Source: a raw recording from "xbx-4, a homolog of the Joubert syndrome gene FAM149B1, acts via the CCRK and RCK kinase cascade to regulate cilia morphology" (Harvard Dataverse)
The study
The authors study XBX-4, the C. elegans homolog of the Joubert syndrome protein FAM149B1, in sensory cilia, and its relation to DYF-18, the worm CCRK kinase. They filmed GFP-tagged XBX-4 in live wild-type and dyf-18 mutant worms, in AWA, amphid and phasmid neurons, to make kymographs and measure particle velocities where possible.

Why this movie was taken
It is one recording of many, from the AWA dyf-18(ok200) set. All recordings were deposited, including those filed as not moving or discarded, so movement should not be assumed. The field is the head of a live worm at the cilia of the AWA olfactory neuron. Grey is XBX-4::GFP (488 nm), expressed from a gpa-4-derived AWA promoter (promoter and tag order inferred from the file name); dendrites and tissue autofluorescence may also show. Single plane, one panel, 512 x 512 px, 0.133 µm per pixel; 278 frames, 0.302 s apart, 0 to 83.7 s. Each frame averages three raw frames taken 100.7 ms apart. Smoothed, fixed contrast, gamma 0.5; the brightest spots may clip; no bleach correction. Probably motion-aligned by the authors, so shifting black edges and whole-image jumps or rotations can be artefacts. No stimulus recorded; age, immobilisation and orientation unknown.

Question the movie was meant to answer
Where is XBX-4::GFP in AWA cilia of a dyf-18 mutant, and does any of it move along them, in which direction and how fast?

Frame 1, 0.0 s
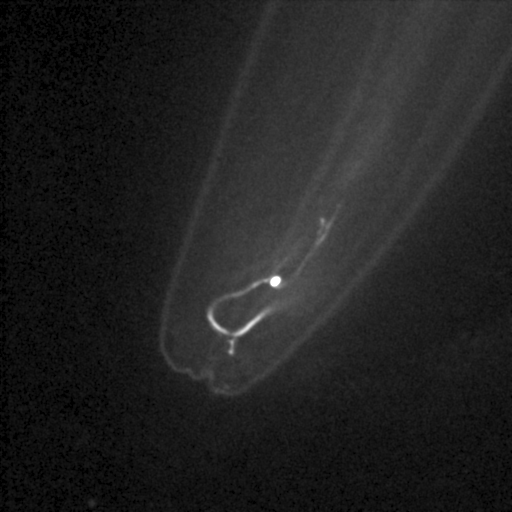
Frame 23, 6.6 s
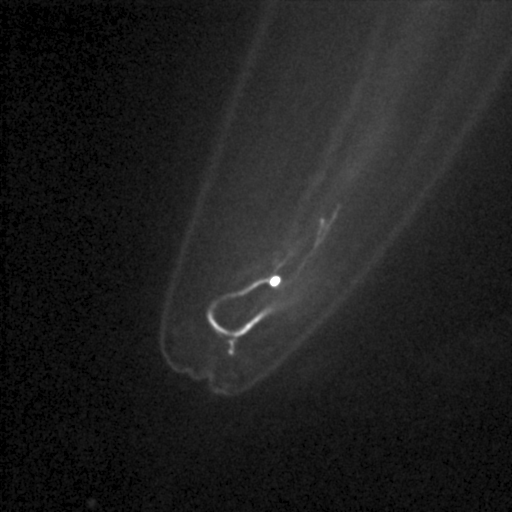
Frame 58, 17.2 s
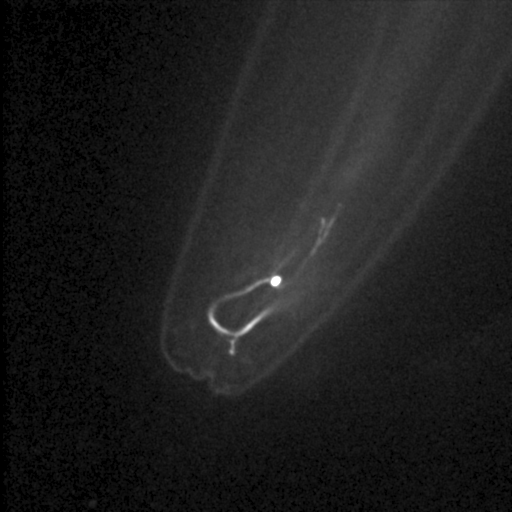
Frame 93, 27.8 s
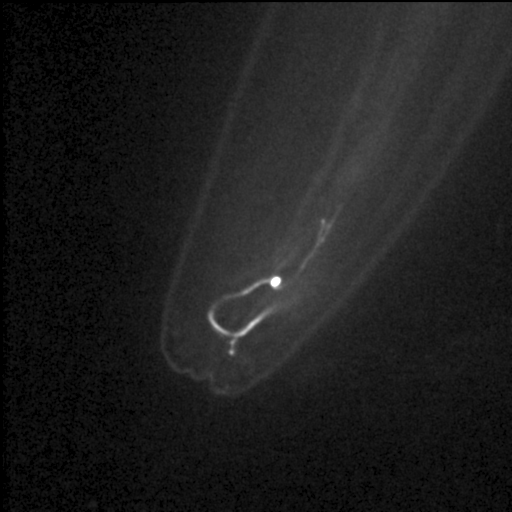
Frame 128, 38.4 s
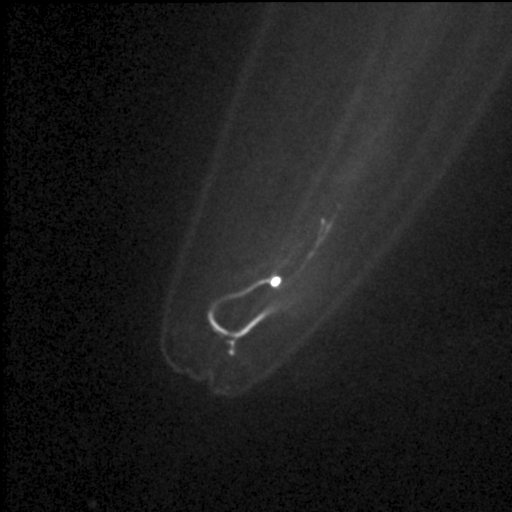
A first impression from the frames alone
XBX-4 trains speed up almost threefold along one path and end faster than the usual OSM-3 speed. Seen: tracked runs go at about 0.67-0.7 µm/s before and around the bend, about 0.8 in the next arm, about 1.4-1.7 over the last few micrometres, and about 1.8-2 in the rear processes, and these values repeat throughout the recording. Known: in other C. elegans cilia kinesin-II is slow (about 0.5 µm/s) and OSM-3 faster (about 1.3 µm/s) [PMC9454703]. Inference: a kinesin-II to OSM-3 handover can explain the rise to about 1.3, but not simply the 1.8-2 beyond the accumulation. Without DYF-18, motors may lack a brake or run on altered microtubules, or the rear runs may use another motor. Most of the acceleration falls in the few micrometres before the accumulation, which suggests a local boundary such as a doublet-singlet transition. Projection of an arm tilted in depth could lower the apparent speed in the fading arm, but is unlikely to explain the whole rise.

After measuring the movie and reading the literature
Ciliary cargo trains speed up far from base
In one worm lacking the kinase DYF-18, clusters of the protein XBX-4 travel a very long, looped cilium at about 0.7 µm per second, speed up to about 1.6 over a few micrometres, and run at about 1.8 in the thin processes beyond; a second such worm shows the slow and fast zones but not the ramp, and whether normal worms do the same could not be tested.

Limits first. No wild-type recording could be used, no motor was imaged, and individual trains could not be followed through the bright accumulation. The ramp rests on one animal.

In this dyf-18 mutant the AWA cilium appears as a long loop: a fading arm, a bend near the nose, a return arm to a very bright accumulation, and thin rear processes. XBX-4::GFP trains run predominantly one way, from the fading arm to the rear tips.

Seen: trains run at 0.67-0.70 µm/s over about 10 µm, including the bend, then curve in the kymograph to 0.9 near 19 µm and 1.54-1.65 at 20.5-23.5 µm. Beyond the accumulation they run at 1.75-1.85, and 1.80-1.95 in the second process. The slow zone, the end of the ramp and the first rear segment hold in 8 of 8 time blocks each; four other blocks are discordant. The rise is 2.6-fold, of which 2.3-fold precedes the accumulation. The first reader's numbers hold, except that 1.8-2 is slightly high.

Could imaging make this? Projection can only lower speeds; it would need about 68° of tilt and over 20 µm of depth, while most of the slow path is as sharp as the fast arm. A mildly blurred stretch lies just before the ramp, so local values may be off. Averaging three raw frames smears a fast train by about 0.5 µm but does not create a position-dependent speed. Fast lags span only about three frames, so rear values carry perhaps 10% uncertainty (estimate). Omitting the focus step does not matter, since both sides agree.

A second mutant, dyf-18_018, shows both regimes, 0.61-0.64 and 1.63-1.68, with scattered fast blocks and an unreadable ramp. Thus two regimes appear in 2 of 6 movies, and the ramp in 1 of 6. The other four show no usable trains, with limited or poor sensitivity. No effect can be assigned to DYF-18.

Inferred: the likeliest explanation is exchange of slow kinesin-II for fast OSM-3 (PMC9454703). Altered tracks or shed load could do the same. The excess over 1.3 µm/s is 25-40% and does not require a third motor or a lost brake. Work on the downstream kinase DYF-5 reports reduced motor speed, by title only.

The deposit includes kymographs and velocities, but the paper is closed here. The same authors state that AWA cilia lack clear segments, and later AWA work measured only the proximal stalk. I found no full positional profile in a dyf-18 AWA cilium in the open papers searched, but the phenomenon is well known: a new case of a known kind.

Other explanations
1. Projection of a tilted path (about 3% as main cause). Turning 1.8 into 0.68 needs about 68° tilt, so 8-10 µm of slow path would span over 20 µm in depth, yet its width is about 0.52-0.69 µm, like the fast arm (0.52-0.59). Against this: the stretch at 15-18 µm, just before the ramp, is mildly out of focus (0.55-0.78 µm). Tilt may change values locally; no z-stack, so not corrected.
2. Same motors, changed track (doublets ending in singlets, or altered tubulin), about 15%. Stabler AWA microtubules without DYF-18 are cited in PMC9454703. Not excluded.
3. Relief from crowding or load as trains shed cargo, about 10%. Signal is dimmer beyond the accumulation, but focus, branching and speed itself also change brightness. Not excluded.
4. Rear processes are another neurite or the contralateral cilium, about 10%. Relay across the accumulation was not shown. This would remove the rear runs from the path but not the 2.3-fold rise before it.
5. Alignment or drift artefact, under 1%: different parts of one frame move at different speeds along a curved path.
6. Loss of a DYF-18-dependent brake, about 10%, may coexist with the others: untestable without a moving wild type.

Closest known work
Nearest opened: PMC9454703 (review). Same slow-to-fast anterograde change with gradual handover from kinesin-II (about 0.5) to OSM-3 (about 1.3 µm/s). What is left as new: the profile in a dyf-18 AWA cilium, with the rise more than 10 µm past the first visible trains and a somewhat faster end speed.
PMC11043347 (opened): position-dependent speed of single kinesin-2, dynein and tubulin molecules near the base; proximal region, other neurons.
PMC9391949 (opened; same authors): AWA cilia lack clearly demarcated middle and distal segments; dyf-18 loss elongates cilia. No velocities in passages read.
PMC11593760 (opened): AWA IFT analysed only in the proximal stalk.
PMC12158429 (opened): OSM-3 autoinhibition; suggests DYF-5/DYF-18 may restrain OSM-3 at the tip. No dyf-18 speeds in passages read.
PMC11217292 (opened): dyf-5 mutations suppress hyperactive OSM-3; no AWA speeds in passages read.
PMC3555793 (opened): MOK knockdown raises anterograde speed in IMCD3 cells from about 0.4 to 0.6.
Burghoorn 2007 (not opened; title): dyf-5 mutation affects kinesin-2 docking and undocking and reduces motor speed, opposite in direction to a lost brake.
Maurya 2019 (not read; a guessed id failed) and PMC12020746 on regional OSM-3 motility (not open) are the most likely places for overlap.

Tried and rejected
Measurements against or not supporting the reading:
- Relay across the accumulation: not found. Bins touching it gave meaningless values (0.48, 2.47, negative; r 0.17-0.33).
- dyf-18_018: slow blocks consistent (8 of 8 at 0.54-0.70), but rear blocks scattered: 10 of 16 at 1.38-1.77 and the outliers 0.49, 0.57, 0.69, 0.85, 1.35 and 1.40. Its 14-18 µm and later correlations are modest (0.37-0.42), with backward peaks up to 0.30. In its later window the rear gave 1.93-1.99 at weak r 0.21-0.23, then nothing. At 5-8 µm no forward peak (r 0.06-0.10). A weak hint of a rise at 4-6.5 µm (0.76, 0.93) is not reliable, as a backward peak was as strong in one window. Lower rear branch: no signal (r 0.06).
- Slant-stack maps agreed in the main movie but ran to the 4 µm/s limit elsewhere from common-mode flicker.
- Wild type, dyf-18_031, dyf-18_035: no usable trains. Injected 0.7 µm/s trains at 12% were clear in wt_059 (r 0.64-0.73) and dyf-18_035 (0.64), weaker in the second dyf-18_035 path (0.32); recovery was poor in wt_082 and dyf-18_031. True modulation is about 6-12% sd. Fast trains (1.8 µm/s) were not injected, so sensitivity to them is unknown.
- Time reversal is only a check that the code signs direction correctly.
Not run: single-track fits, 3D path correction, motor imaging, motor mutants (last three not possible here).

